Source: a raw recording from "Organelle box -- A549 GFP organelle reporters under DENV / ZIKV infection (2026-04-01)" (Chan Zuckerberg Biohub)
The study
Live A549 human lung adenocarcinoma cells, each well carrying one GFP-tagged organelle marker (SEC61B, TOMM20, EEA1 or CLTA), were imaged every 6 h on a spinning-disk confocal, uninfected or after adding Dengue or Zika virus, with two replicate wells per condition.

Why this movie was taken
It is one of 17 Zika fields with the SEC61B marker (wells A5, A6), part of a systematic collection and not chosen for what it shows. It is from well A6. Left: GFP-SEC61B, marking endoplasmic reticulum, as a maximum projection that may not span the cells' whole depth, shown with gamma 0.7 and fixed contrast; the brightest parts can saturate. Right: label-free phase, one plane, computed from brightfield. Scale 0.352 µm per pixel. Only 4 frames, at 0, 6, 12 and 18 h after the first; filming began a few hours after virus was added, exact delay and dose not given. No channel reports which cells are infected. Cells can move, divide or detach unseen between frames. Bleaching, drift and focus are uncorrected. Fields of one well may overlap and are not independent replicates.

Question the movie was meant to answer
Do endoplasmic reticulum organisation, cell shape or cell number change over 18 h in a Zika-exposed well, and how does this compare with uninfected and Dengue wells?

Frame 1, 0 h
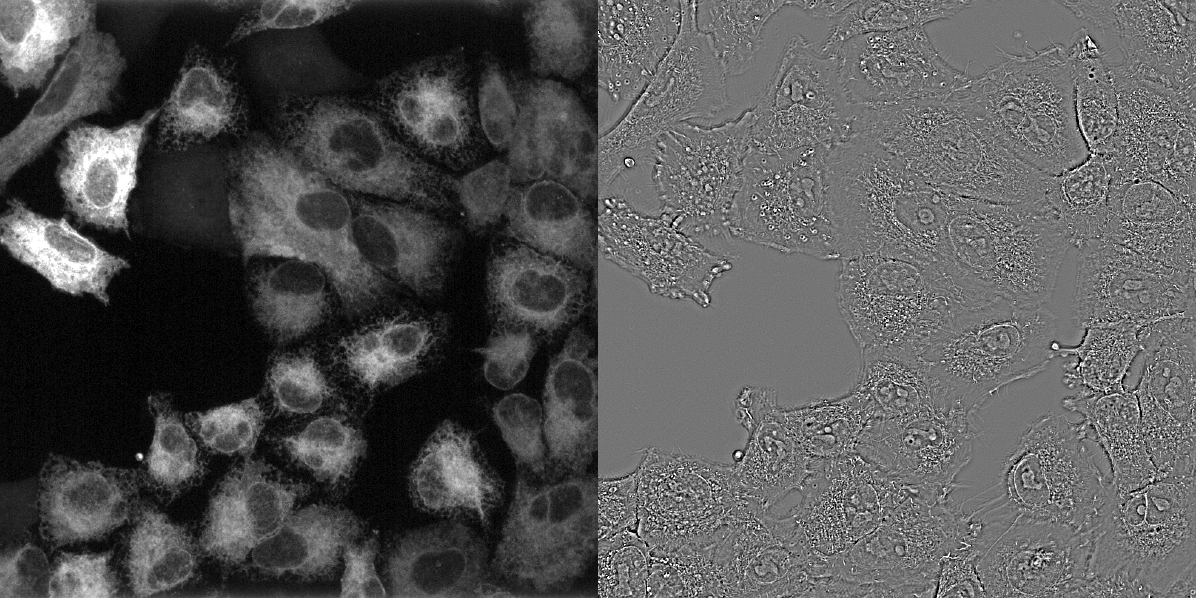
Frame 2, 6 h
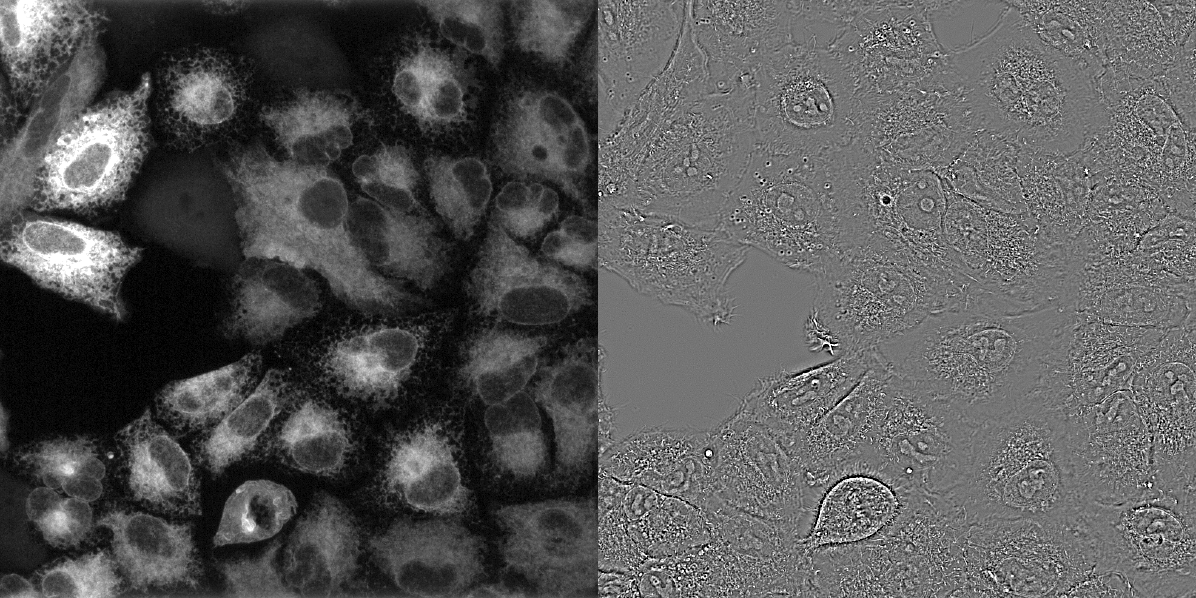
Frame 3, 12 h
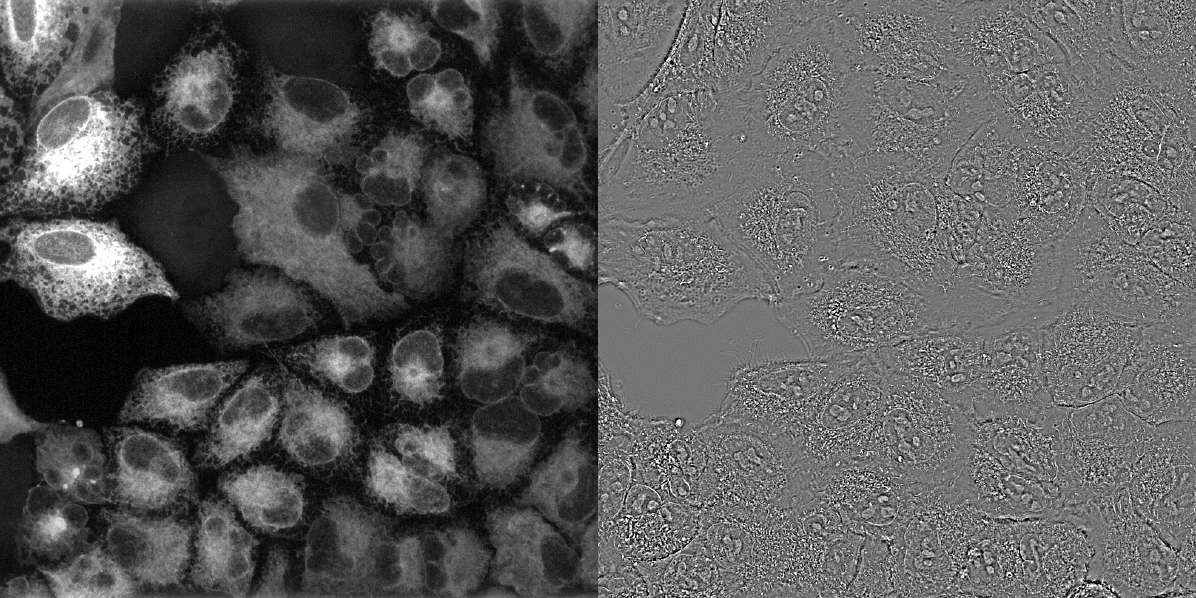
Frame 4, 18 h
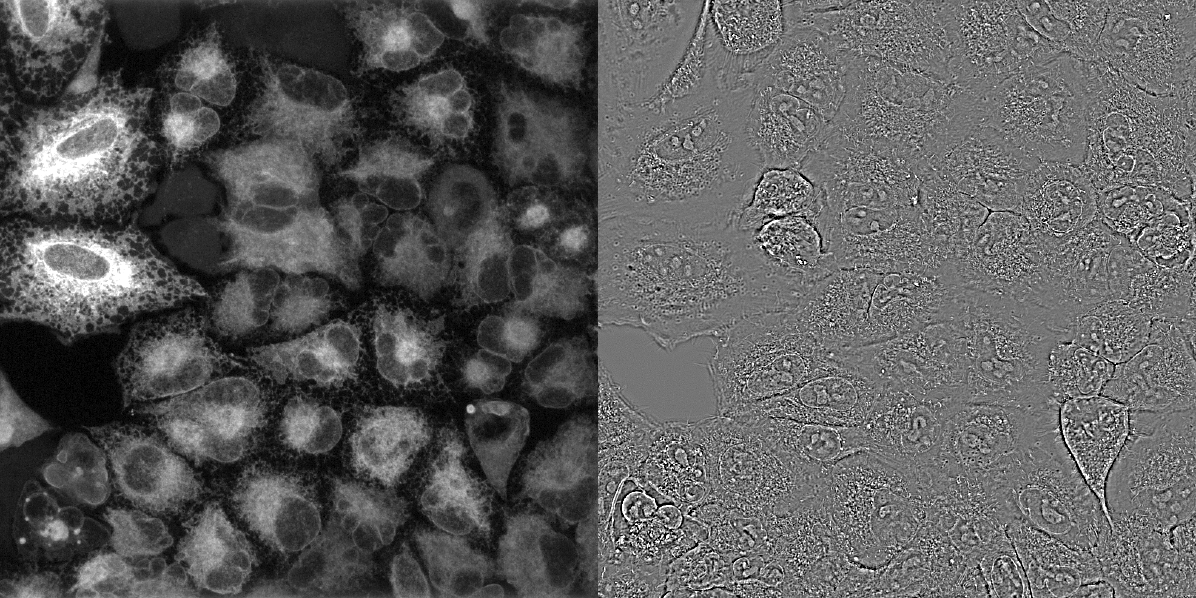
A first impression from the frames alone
Scattered bright ER spots and strands become one compact perinuclear mass in both neighbours within 6 h. Frames: at 12 h both cells hold a bright perinuclear SEC61B mass plus separate spots and strands in thinned ER. At 18 h each holds a single compact mass beside a lobed nucleus, with sparse ER elsewhere. Known: Zika and other flaviviruses gather ER into perinuclear replication compartments. Inference: clusters converged along microtubules, or outlying clusters dissolved while the main one grew. The same end state in two neighbours suggests a shared trigger or shared age of the process. A Sec61 subunit collecting in the mass would also be notable, because translocon-bearing ER would then be concentrated there and not excluded.

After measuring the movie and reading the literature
ER masses round up in two Zika-exposed cells
In two neighbouring, probably sister, cells in a Zika-exposed well, an irregular bright ER mass with arms became a smaller, rounder mass within six hours while losing signal; whether outlying spots joined it or vanished cannot be told, and perinuclear ER masses of this kind are already published for Zika infection.

Two things the claim needs cannot be tested in this movie: whether these cells are infected, and where each spot went. With that said, flaviviruses are known to gather endoplasmic reticulum (ER) beside the nucleus, and the first reader saw two adjacent cells in which ER spots and strands became one compact mass.

The shape change is real in 2 of 2 cells. At 12 h each has a bright mass with arms; separate spots are clear only in cell A. At 18 h each has one rounded mass, solidity rising from 0.77 and 0.68 to 0.93. Redrawing the outlines with random error does not alter this. But the mass already dominated at 12 h, and its area, excess signal and share of cell signal all fell. Detached spots held at most a few percent of the mass excess, so they did not build it. They either joined or vanished.

Could imaging produce it? Nothing saturates. Artificial blur makes A look as round as at 18 h, though not B, and does not reproduce the shrinkage in either. Neighbour means do not fall. A change of depth within a limited projection remains possible, and B is close to the frame edge.

The two are probably sisters, since one cell fills the site at 0 h and two at 6 h (inference). Shared descent explains the timing without a trigger passing between neighbours.

Dense masses occur by eye in 2 of 2 other Zika fields and 1 of 1 Dengue field, and in 0 of 2 uninfected fields. The automated peak count is a weaker test: it was already high at 0 h in the main field and includes debris. Lobed nuclei are common without virus. The sequence itself did not repeat: in 4 of 4 other Zika cells followed, outlying bodies increased, and solidity rose in only 2. Mass signal fell in all 4 but rose in the one Dengue cell.

The record reports no phenotype. The nearest paper, PMC10754076, shows Zika ER clusters growing, merging and converging near the nucleus in HeLa cells, with viral proteins and dsRNA, independently of microtubules. Another describes one viroplasm beside a bean-shaped nucleus. What is left as new is a possible late loss of SEC61B from mature masses, in six hand-chosen cells with depth uncontrolled. Mechanism and selective SEC61B enrichment are untested.

Verdict: a probable late stage of a known virus-associated ER condensation, of low interest.

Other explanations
1. Spots dissolved or left the projection while the mass rounded up. For: signal falls; spots were few. Mass excess also falls from 12 to 18 h in all 4 other Zika cells followed (207 to 164, 101 to 55, 470 to 255, 418 to 242), so loss is not special to the pair. Against: nothing direct. About 50%; merging and loss may coexist.

2. Late cytopathic rounding or early death. For: strong phase contours at 18 h; B's outlined area falls 287 to 226 um2. Against: A's rises 499 to 566 um2. About 25% as main contributor.

3. Focus or depth. Blur alone can make A look round, not B, and does not give the area loss. A true z-shift through a limited projection was not simulated and could remove signal. About 15% for most of the change; saturation excluded.

4. Microtubule transport, the first reader's mechanism. Untested here. Published cluster motion is nocodazole-insensitive, although viroplasm organisation in SNB19 cells needs microtubules. About 15%.

5. Ordinary crowded-culture ER. Lobed nuclei and diffuse caps are common in uninfected cells, so they do not mark infection; the dense sharp-edged mass was not seen there. About 10%.

6. Selective SEC61B enrichment. Cannot be judged without a second ER marker.

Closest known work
PMC10754076 (opened, passages), nearest: live super-resolution imaging of ER in Zika-infected HeLa cells. Same: ER clusters merge, move to the nucleus and converge in one dense mass with viral proteins and dsRNA; Dengue alike. Different: RR-mNeonGreen, HeLa, 2 min or 2 h spacing, total area increases, motion independent of microtubules. Its Figure 2 caption suggests it shows this sequence; the image was not seen. Left as new: only a possible late shrinkage, and the marker and cell line.

PMC8699624 (opened, passages): Zika condenses ER into one toroidal or spherical viroplasm beside a bean-shaped nucleus in SNB19 cells.

PMC13517270 (opened, passages): Zika NS3 alone makes a similar, mostly spherical, ER-recruiting compartment.

PMC9640912 (opened, passages): perinuclear ER signal rises in Dengue-infected but not mock cells, live.

PMC11915877 (abstract only): Japanese encephalitis NS1 concentrates ER near the nucleus.

PMC12699421 (opened): no match for Sec61, A549 or perinuclear in the readable part.

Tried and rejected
- Absolute blob counts: dominated by bright cells in the main field. Local-contrast counts: high already at 0 h there; thumbnails show edges, debris and repeated peaks, so they are not cell counts.
- Local small-spot counts gave no rise in the main field (59 to 61 from 0 to 18 h at 0.8).
- Mass growth by spot fusion: not supported as a net effect.
- Hand-outline error as the cause: rejected by jitter.
- Blur as the whole cause: rejected for the area loss, not for A's roundness.
- Bleaching as the cause: not supported by neighbour means.
- Two neighbours as independent events: rejected as unsafe.
- Search for infection shared by sister cells: nothing relevant.

